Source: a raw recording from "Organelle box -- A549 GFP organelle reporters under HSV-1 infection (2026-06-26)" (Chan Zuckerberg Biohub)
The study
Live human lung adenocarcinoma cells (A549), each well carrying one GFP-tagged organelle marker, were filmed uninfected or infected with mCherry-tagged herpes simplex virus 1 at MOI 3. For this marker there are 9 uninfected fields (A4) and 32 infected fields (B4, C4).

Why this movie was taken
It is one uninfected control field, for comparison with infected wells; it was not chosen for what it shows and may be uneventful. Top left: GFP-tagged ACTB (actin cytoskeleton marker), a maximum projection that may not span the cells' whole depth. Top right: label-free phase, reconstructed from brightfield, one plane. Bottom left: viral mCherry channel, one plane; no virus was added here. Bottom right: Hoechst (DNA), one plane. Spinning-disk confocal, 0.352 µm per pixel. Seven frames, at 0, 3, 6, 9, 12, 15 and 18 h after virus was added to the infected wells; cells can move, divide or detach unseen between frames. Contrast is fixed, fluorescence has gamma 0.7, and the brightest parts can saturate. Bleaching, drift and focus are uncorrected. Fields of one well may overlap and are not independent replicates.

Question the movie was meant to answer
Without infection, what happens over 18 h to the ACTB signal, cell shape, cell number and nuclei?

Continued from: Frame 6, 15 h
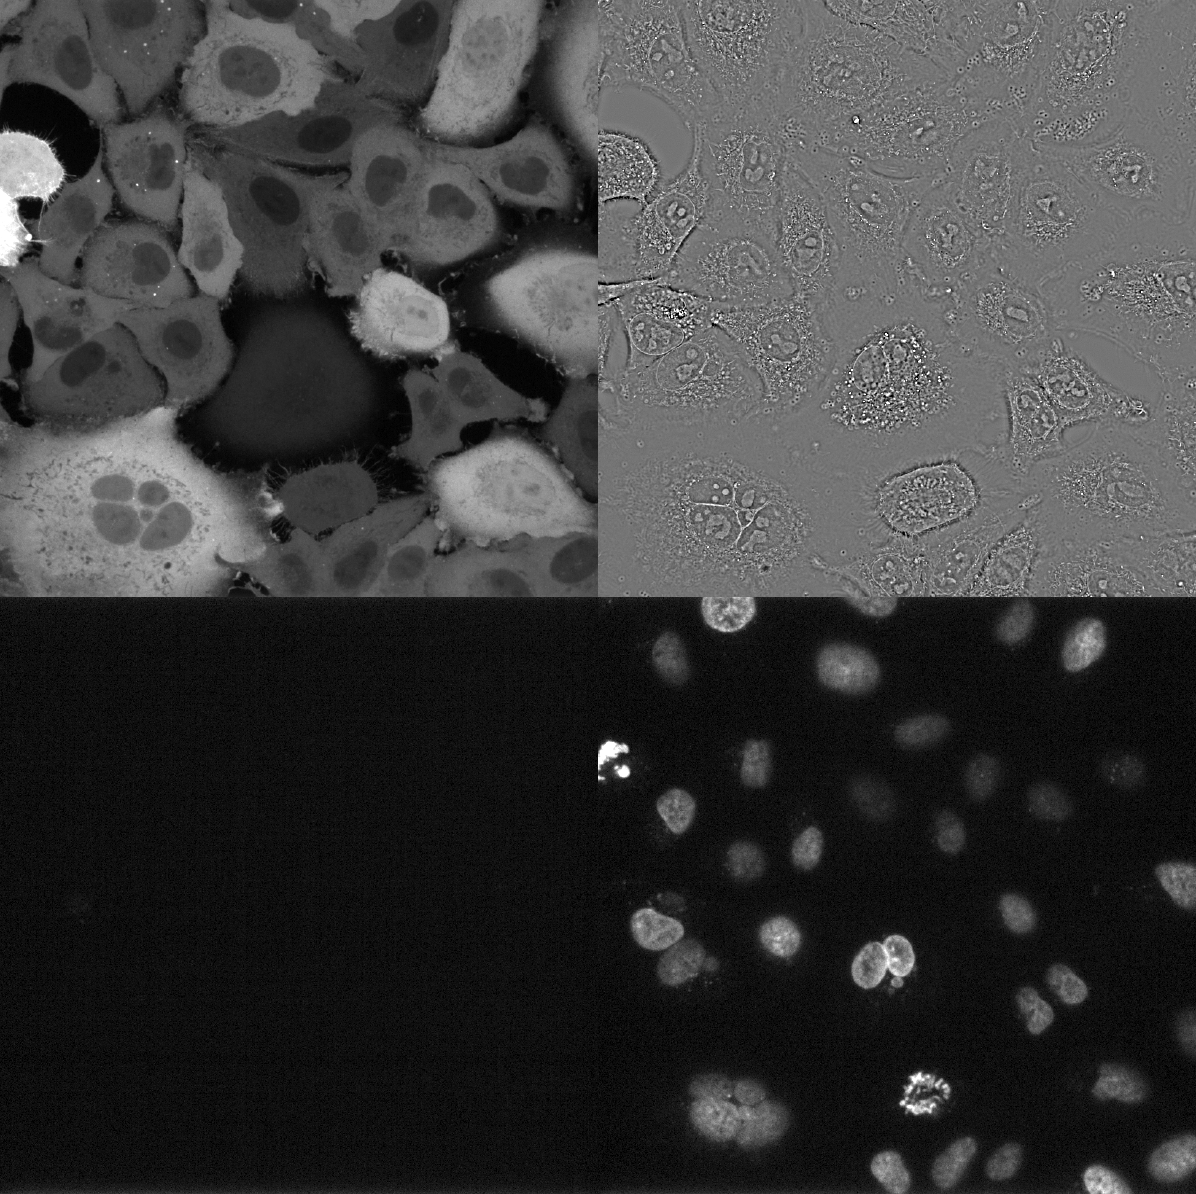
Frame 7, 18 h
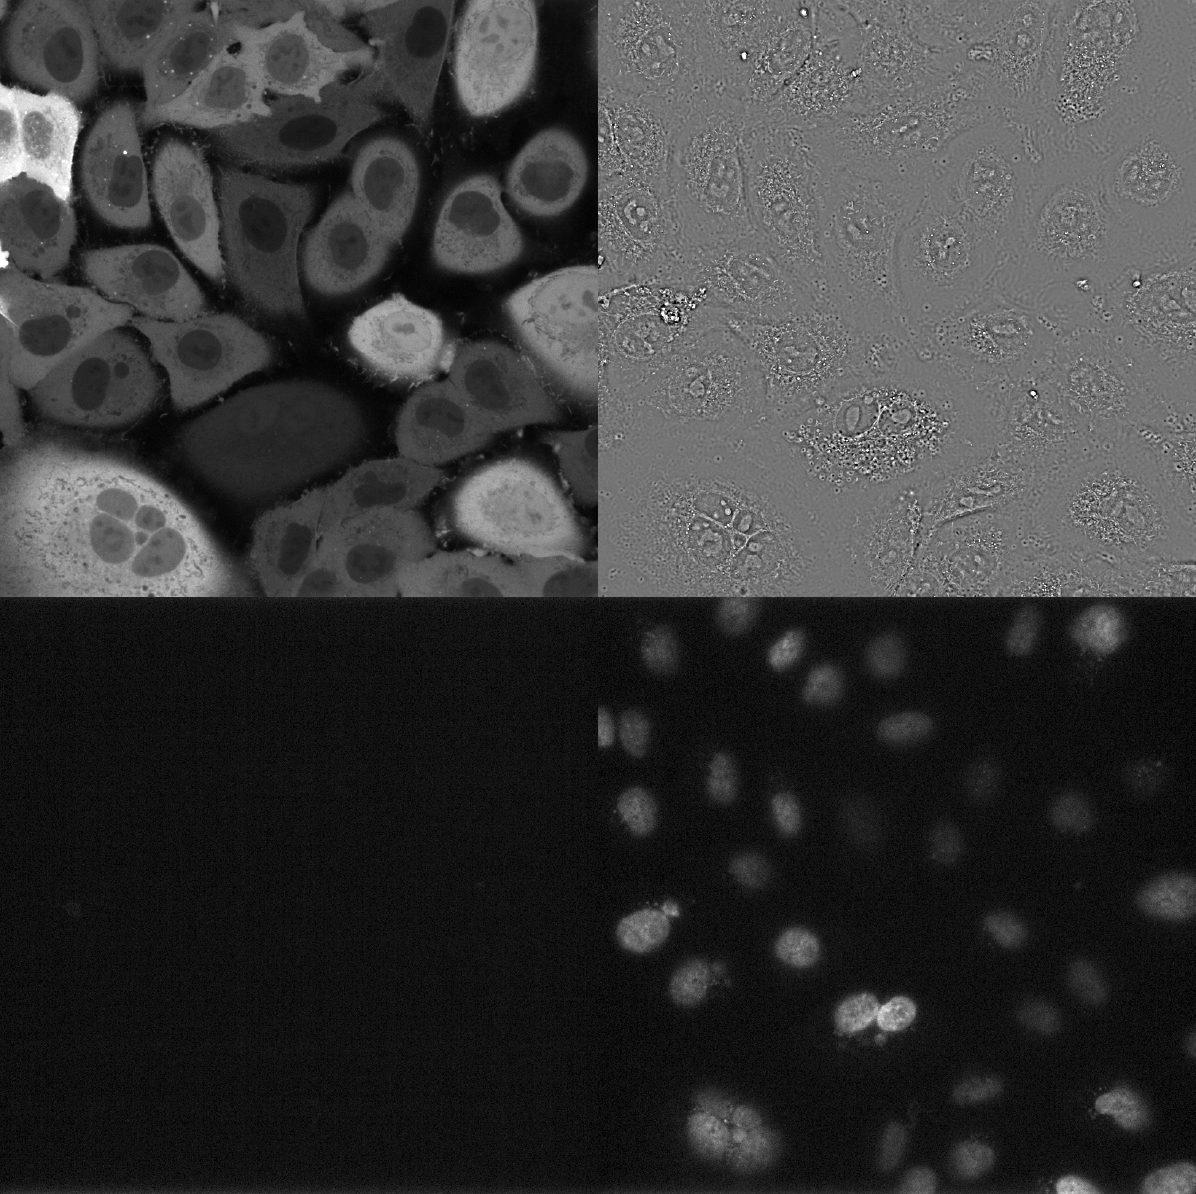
The uninfected population is still dividing at 18 h and rebuilding interphase cells. The prometaphase cell below the vacuolated one is gone. Two cells with irregular interphase nuclei flank a narrow cleft near its site and are probably its daughters, although mixing with neighbours leaves the lineage uncertain. At the left edge, the very bright rounded cell has probably given way to a flattened bright area with two intact nuclei. An ACTB-rich seam runs between the nuclei, which favours two daughter cells over failed cytokinesis and weakens the 15 h suggestion of death. Near the top, the large-nucleus cell has been replaced by two equally bright neighbours with smaller nuclei, so it probably divided as well.

Many cells on the right look smoother, rounder and more separated in ACTB, but phase shows cell material across essentially the whole field, including these gaps. True retraction is therefore unlikely: the ACTB projection probably lies above the thin lamellae. Dimmer Hoechst may also reflect bleaching or dye dilution as cells divide. Both multinucleate cells survive, the vacuolated one now oval. Without virus, shape and number change through motility and division, while interphase ACTB stays mostly diffuse and no widespread rounding or death is clear.

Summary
Uninfected A549 cells use a cycling actin pool to crawl, round up for mitosis and respread. At 0 h they form a subconfluent layer, covering about 70% of the field in phase, with mostly diffuse GFP-ACTB and varied nuclei. Between 0 and 6 h they migrate and change polarity; frilly ACTB patches sit mainly on thin lamella margins. At 6 h a bright cell is in probable prometaphase, with condensed chromatin and ACTB filling its former nuclear area, and a dim cell is in probable prophase. By 9 h each has been replaced by two matched cells with nuclear shadows, so the nuclear barrier and cortex were rebuilt within 3 h. More divisions, mostly inferred from before-and-after frames, follow through 12 h. At 15 h another cell is in prometaphase, and a very bright cell at the left edge is rounded with clumped chromatin. By 18 h interphase cells occupy both places. Proliferation and spreading close nearly all the open space. Two multinucleate cells survive throughout, and no cell clearly dies.

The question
Mostly answered for this field. Interphase ACTB stays mainly diffuse with few stress fibres, and redistributes clearly only in mitosis (6 and 15 h). Median signal in the ACTB-positive area is about a fifth lower at 18 h than at 0 h, but bleaching and focus are uncorrected. Cells crawl, spread, round and respread, without widespread collapse: phase cover rises from about 72% to 95% by 9 h and is essentially complete by 18 h. ACTB cover is lower and uneven (about 50% to 84%) because the projection often misses thin lamellae, so ACTB outlines alone misstate spreading and retraction. Nucleated cells in the field rise from roughly 24–26 at 0 h to about 35–36 at 18 h. About eleven probable divisions could account for most of this, but migration across the edges means it is not a growth rate. Most nuclei keep an interphase form, and lobed and multiple nuclei persist. Hoechst falls by about a third here and in another uninfected field of the same well, so bleaching or dye dilution probably adds to focus. One field with 3 h gaps cannot give rates or establish a difference from infection.

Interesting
A refractile granular body, about 12 µm across, lies between cells at the left at 0 h, is inside a cell's outline by 3 h, leaves a hole in its ACTB by 12 h and is about 7 µm across at 18 h. Weak Hoechst and very faint mCherry-channel signal accompany it, so that channel is not strictly empty. It is probably an engulfed corpse being degraded (moderate confidence); airway epithelial cells elsewhere can engulf apoptotic cells (PMC7448217). LAMP1 staining, faster imaging and emission spectra would test this, and it could matter for viral thresholds.

The giant cells keep clustered nuclei, and the vacuolated one and some neighbours have small extra nuclear bodies. No sampled frame shows either giant cell in mitosis. Failed division followed by arrest is possible (low to moderate confidence). Faster imaging, with lamin, centrosome, p21 and EdU labelling, would test it.

Cells migrate while showing few ACTB fibres. The projection misses much of the basal lamella where fibres would lie, and unpolymerised signal may hide others (moderate to high confidence that visibility is limited). The tag may also contribute: C-terminal actin fusions assemble poorly and N-terminal ones can disturb actin dynamics (PMC10957077), but its position is not given here. A stack including the basal plane, phalloidin in the same cells, FRAP and comparison with untagged A549 would distinguish these.

